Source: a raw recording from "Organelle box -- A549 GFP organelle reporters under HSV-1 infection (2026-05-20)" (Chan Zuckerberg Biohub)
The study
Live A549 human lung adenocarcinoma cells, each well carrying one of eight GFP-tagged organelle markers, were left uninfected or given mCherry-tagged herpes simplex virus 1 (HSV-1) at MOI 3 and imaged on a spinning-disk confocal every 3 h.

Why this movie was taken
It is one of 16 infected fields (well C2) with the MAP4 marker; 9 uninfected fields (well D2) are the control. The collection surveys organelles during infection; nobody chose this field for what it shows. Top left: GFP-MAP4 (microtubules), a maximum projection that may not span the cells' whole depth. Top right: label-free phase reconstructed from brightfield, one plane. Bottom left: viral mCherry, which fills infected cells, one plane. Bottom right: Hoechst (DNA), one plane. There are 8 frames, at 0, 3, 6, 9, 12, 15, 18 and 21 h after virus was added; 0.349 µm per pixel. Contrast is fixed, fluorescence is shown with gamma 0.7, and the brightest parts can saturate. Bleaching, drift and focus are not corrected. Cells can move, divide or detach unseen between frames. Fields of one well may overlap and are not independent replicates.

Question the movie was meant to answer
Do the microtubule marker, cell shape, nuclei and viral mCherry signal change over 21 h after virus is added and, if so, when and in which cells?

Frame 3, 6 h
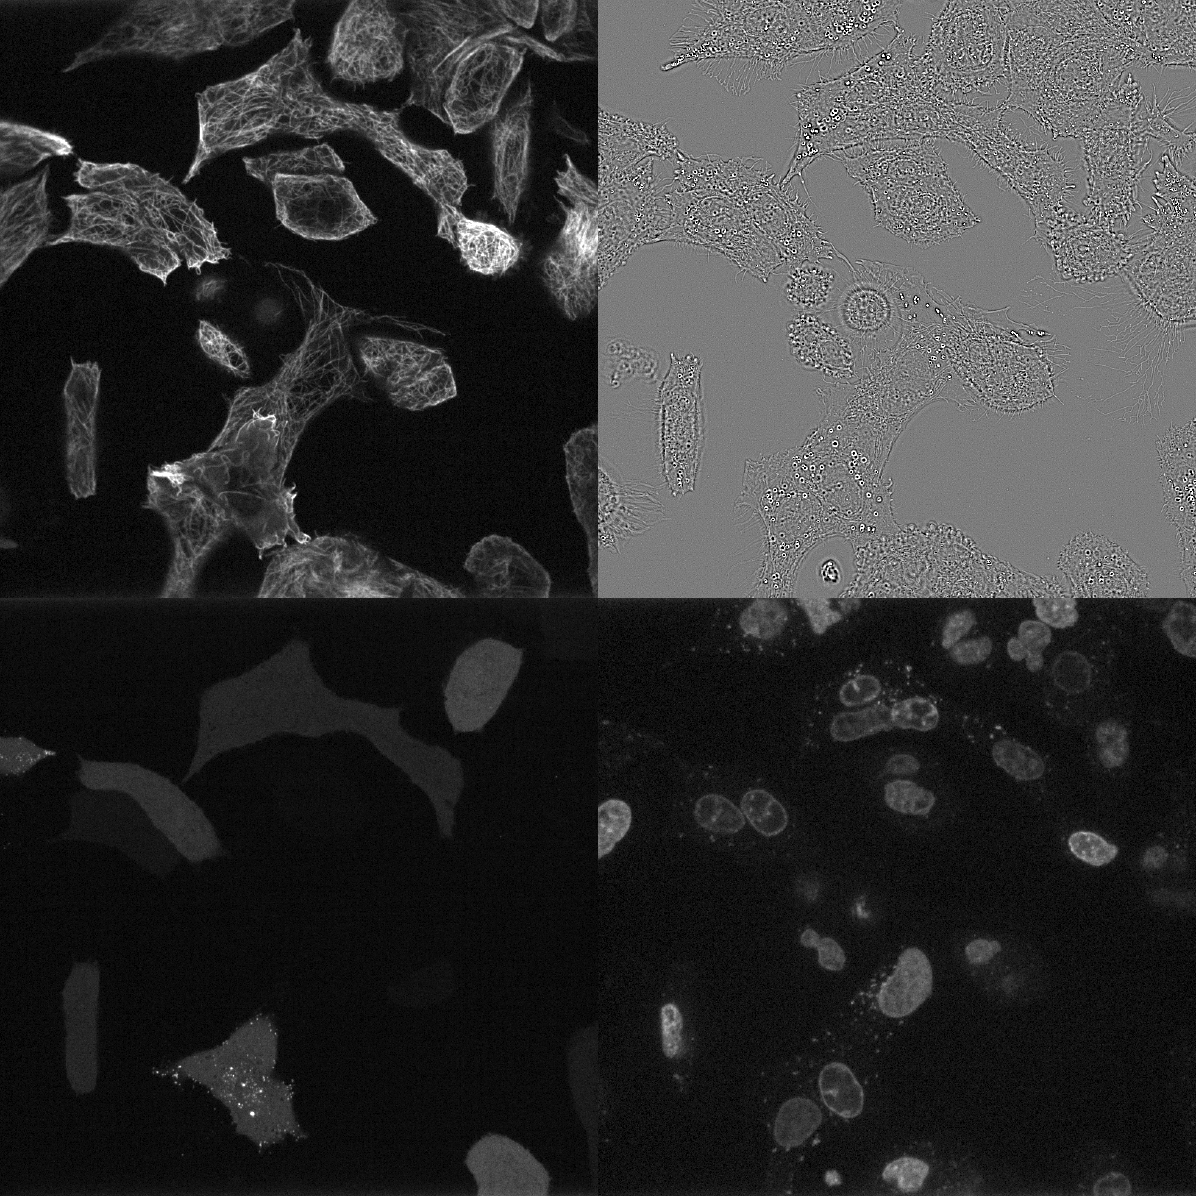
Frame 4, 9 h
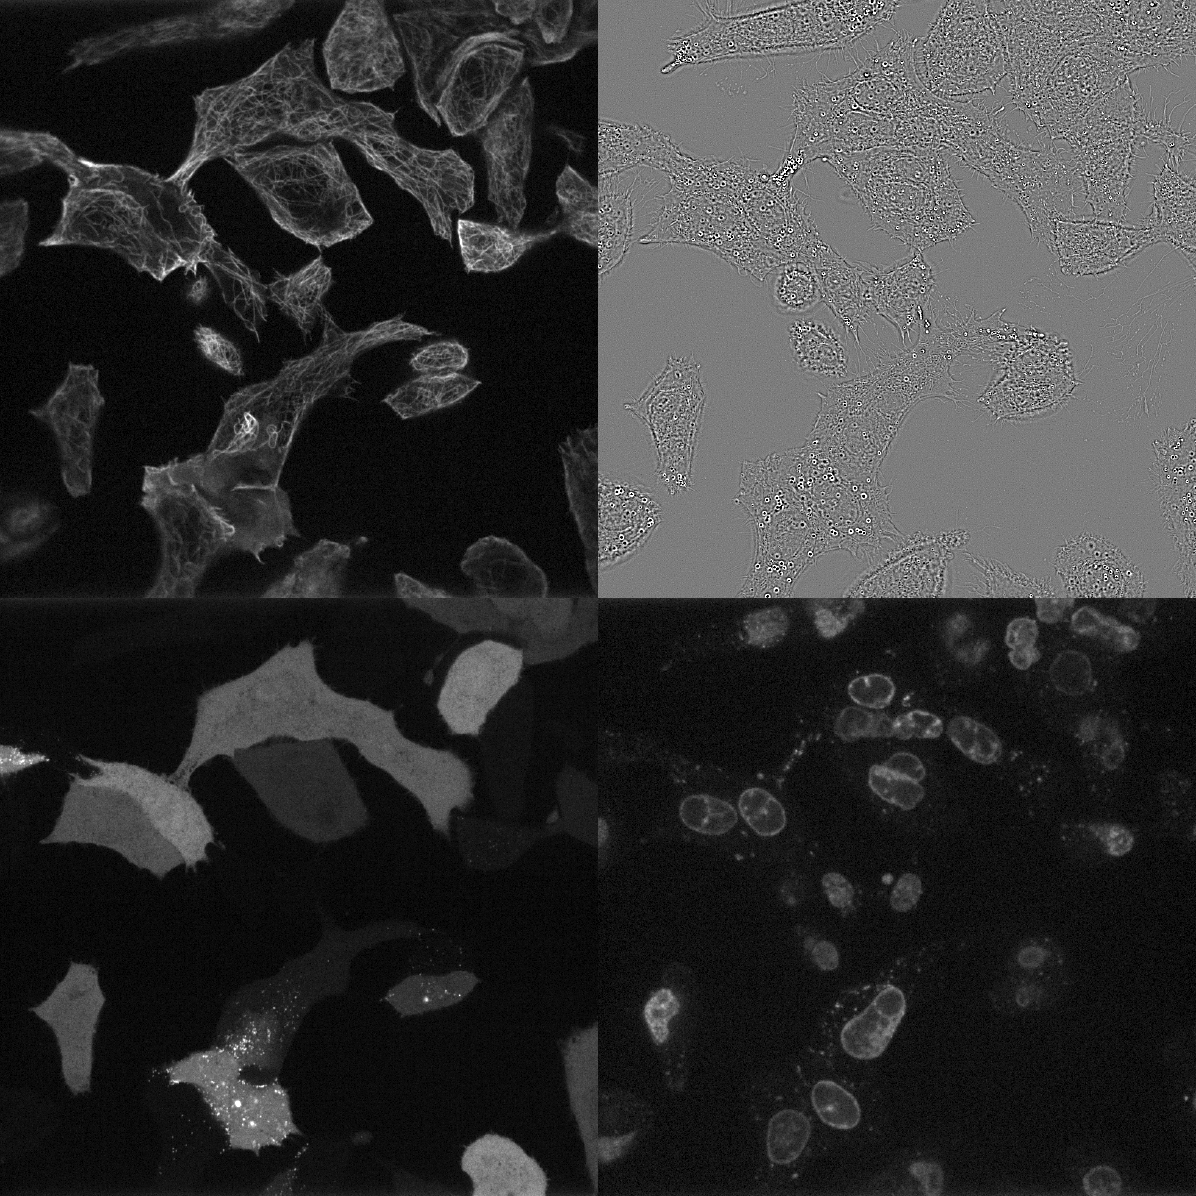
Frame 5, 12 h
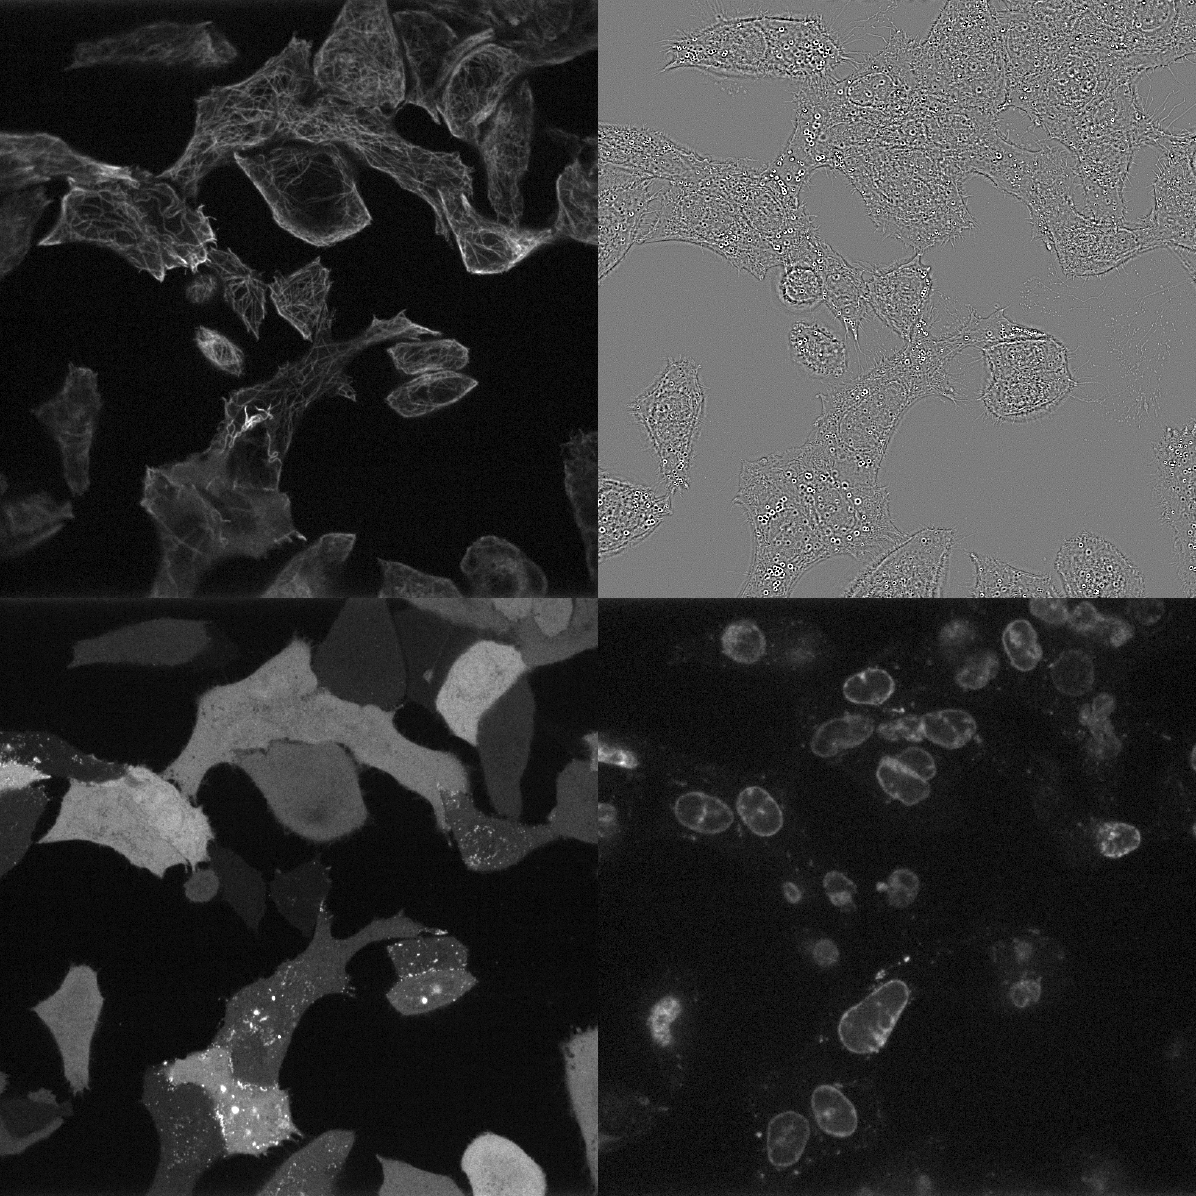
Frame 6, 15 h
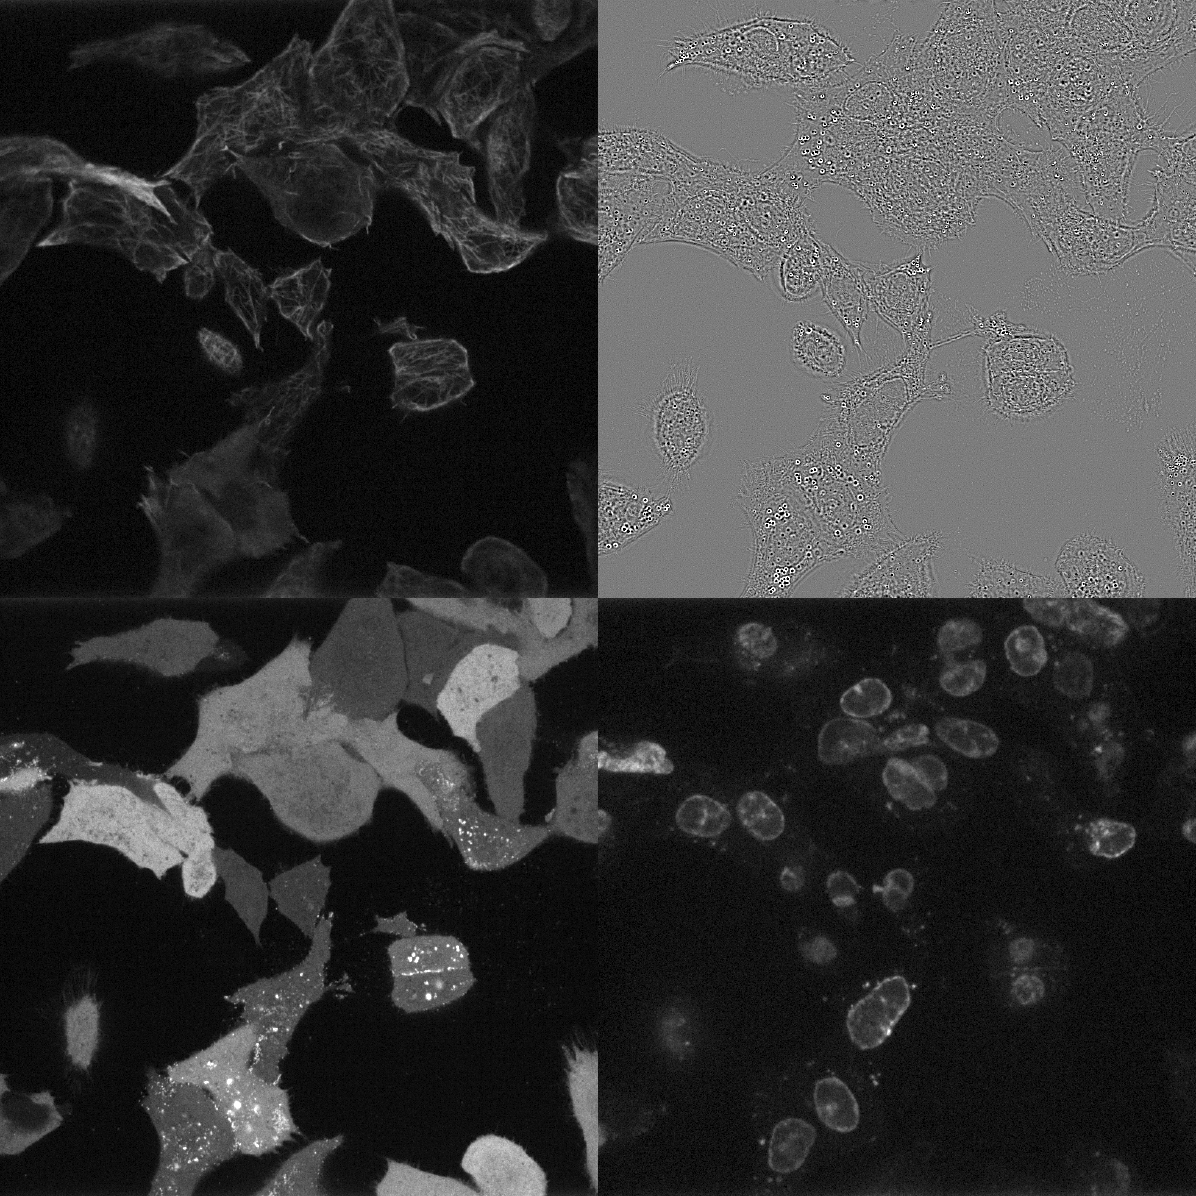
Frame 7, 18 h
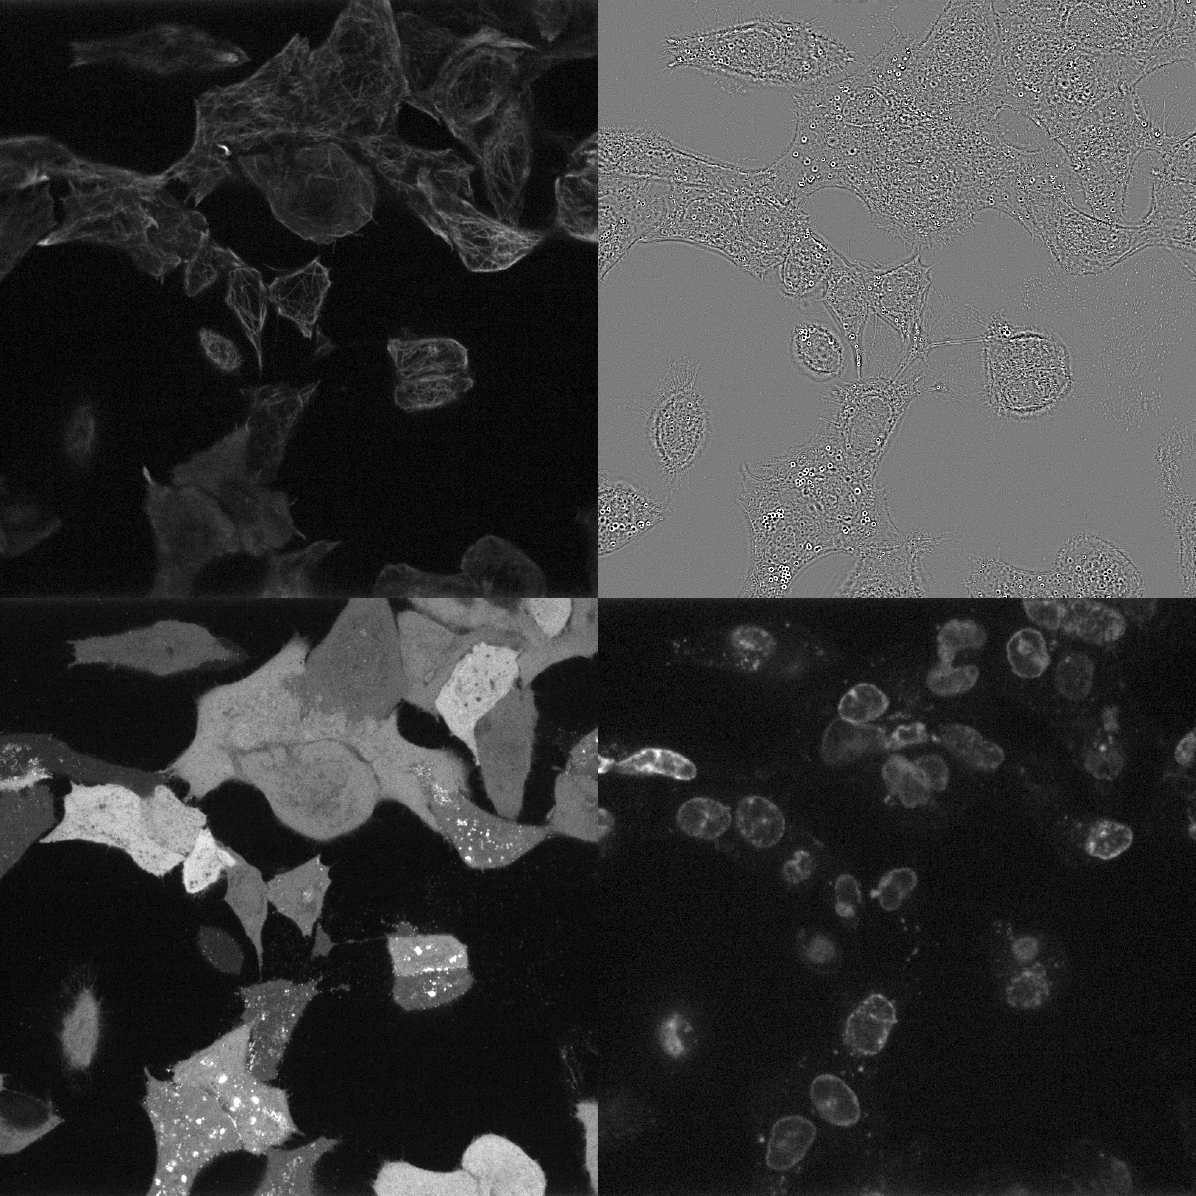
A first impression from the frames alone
MCherry puncta mark a contiguous subset of cells and coarsen, independently of mCherry level. Seen: puncta appear by 6 h in the lower-central cell, then in the long central cell and right-hand pair, and separately in the cell at the arch's right foot. Many fine dots give way to fewer, larger ones by 18-21 h. The left pair and upper-right cell are as bright or brighter but lack comparable puncta. Some recipients carry puncta before strong diffuse mCherry. Inference: level-driven aggregation alone does not explain this. Transfer of infected-cell material into neighbours, followed by endolysosomal fusion (mCherry tolerates acid and proteolysis well), would fit both the spatial clustering and the coarsening. Overlapping cell edges remain possible.

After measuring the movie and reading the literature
Viral red protein clumps in some cells only
In all four infected fields opened, some herpes-infected cells gather the virus's red marker into bright dots while equally red cells stay smooth, but where the dots sit and whether they pass between touching cells are not shown.

Not testable here: what the dots are made of, and whether they pass between cells. No compartment label, construct or resistant recipient is available, and the contact test came out against a general rule: it is significant alone in 1 of 4 infected fields.

What is seen is a split among infected A549 cells. Most fill evenly with viral mCherry; about a third of outlined regions (38 of 119 at 12 h, 44 of 140 at 18 h) carry more than 2 dots per 1000 px. Both kinds occur in 4 of 4 infected fields, and 2 of 2 uninfected fields have no dots. The lower-central cells and the larger arch cell are similarly red at 21 h, yet hold 103 and 14 dots, or 102 and 8 with an absolute threshold.

Brightness does not explain the split in 7 of 8 field-times; C_2_9 at 12 h is positive (0.44, p=0.02). Of 16 punctate outlines 14 kept some puncta from 12 to 18 h, and 8 of 43 smooth ones became punctate, but rank persistence is significant in only 2 of 4 fields.

Coarsening is weak. Large dots increase, but median size has no trend in the lower-central box, and totals fall in only 1 of 4 boxes. Rising brightness and saturation also enlarge dots.

Spread between neighbours is undecided. Two almost mCherry-negative cells carry dots at 9 h, and in main dim-cell dots are denser beside punctate than smooth bright cells. Other fields are mixed, and without main the pooled contact correlation is 0.04 (p=0.24) at 12 h and 0.14 (p=0.02) at 18 h. Both dim cells expressed mCherry themselves 3 h later, so the dots may be their own product. Wrongly split outlines would mimic contact similarity.

Location is mixed too. At 9 h dots are over-represented over nuclei in 4 of 4 fields; at 15-21 h they are depleted in 3 of 4, not in main. One contact, between the right-hand pair, carries an mCherry line, clearest at 15 h; others were not measured.

mCherry is one plane, so projection cannot make these dots, but a smooth cell could hide dots out of plane. The flat, bright arch makes that less likely as a general cause.

Best guess: cytoplasmic endolysosomal or viral assembly/egress compartments (35-40%); aggregation 25%, transfer 15%, viral variant 10%, artefact 5%. The nearest paper opened, PMC7948757, shows gC-mCherry on viral membranes, so dots alone may be ordinary; what I did not find in print is the smooth/punctate split at equal level.

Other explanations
1. Transfer of mCherry-bearing particles to neighbours and endolysosomal fusion (reader's idea), about 15%. The decisive test, marked infection-resistant recipients, cannot be run here. FOR: dots in two nearly negative cells; dim-cell spots per 1000 px beside punctate/smooth bright cells in main 0.45/0.11, 3.74/0.87, 6.88/2.47 at 6, 9, 12 h; pooled contact correlation 0.22, p=0.003 (12 h) and 0.16, p=0.0065 (18 h); without main, 18 h 0.14, p=0.02. AGAINST: without main, 12 h 0.04, p=0.24; other fields beside punctate/smooth: C_2_0 0.27/0.35 (6 h), C_2_7 1.39/1.70 (12 h), C_2_9 0.34/0, 1.13/1.21, 4.02/2.64 (6, 9, 12 h; few spots); dim cells far from any bright cell also have dots (main 1.5 at 9 h, 3.3 at 12 h). Both dim cells were visibly expressing mCherry 3 h later (2 of 2). Split outlines inflate contact similarity.
2. Aggregation, cytoplasmic or nuclear, set by cell state, about 25%. FOR: globular enlarging dots; early excess over nuclei in 4 of 4 fields. AGAINST: level alone does not predict it; later depletion over nuclei in 3 of 4; the one contact line.
3. Variant virus in the stock, about 10%. FOR: 14 of 16 outlines above 2 per 1000 px at 12 h remained above 1 at 18 h. AGAINST: 8 of 43 smooth outlines rose above 2; rank persistence significant in only 2 of 4 fields (0.85, 0.51; others 0.27, p=0.25 and 0.15, p=0.51). No genotype.
4. Artefact for the whole effect, about 5%; more likely for the haze over the long cell at 9 h and part of the enlargement. mCherry is one plane, so projection cannot create dots; but a smooth cell may hold dots out of plane, and overlap, gamma and saturation alter apparent size.
5. Pre-existing granules: refractile granules in the lower-central pair at 0 h; across cells phase texture does not predict puncta (0 of 8 significant), though spots lie in locally stronger phase texture.
Remainder unassigned.

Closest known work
Nearest: PMC7948757 (opened, passages only): live HFF cells, eYFP-ICP0/gC-mCherry HSV-1; gC-mCherry gathers at juxtanuclear envelopment sites, later on fragmented membranes; stages vary between cells. Same: viral mCherry on compartments, cell variation. Differs: known envelope fusion. What is left as new: smooth and punctate cells at equal level of a filling reporter.
PMC12716837 (opened): gM-mCherry vesicles and particles in cytoplasm and between cells; fusion, cryogenic cells.
PMC8704881 (opened): review, virions delivered to cell junctions.
PMC5923088 (opened): HSV-1 microvesicles endocytosed by naive cells; purified vesicles, HOG/CHO cells.
PMC3931630 (opened): mCherry persists in lysosomes; no virus.
PMC6570482 (opened): single-cell variability of HSV-1 expression, not of marker texture.
PMC3432071 (opened): badly tagged VP26 aggregates in nuclei; late dots here mostly do not match, early ones might.
Abstracts only, not opened: PMC5742154, PMC4959669, PMC11406995.

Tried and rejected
Field-wide mean spot size as a coarsening test: barely changes (12.4 to 15.0 px). Colocalisation with Hoechst dots: inconsistent (z -2.1 to 2.9); with GFP-MAP4 and phase positive in all fields, but control points lay partly outside cells, so not used as evidence. GFP level against density: one of eight significant and negative (C_2_7 18 h, -0.53, p=0.001), not interpreted. Incoming fluorescent particles at 0 h: undecided. Left-pair box counts not used, because the box includes part of a punctate cell; other boxes also include neighbours. Not run: hand-corrected outlines, the other 12 infected fields (five-movie limit; three of them listed and opened), the LAMP1, EEA1 and RAB11A wells (not offered), other contacts for a line.

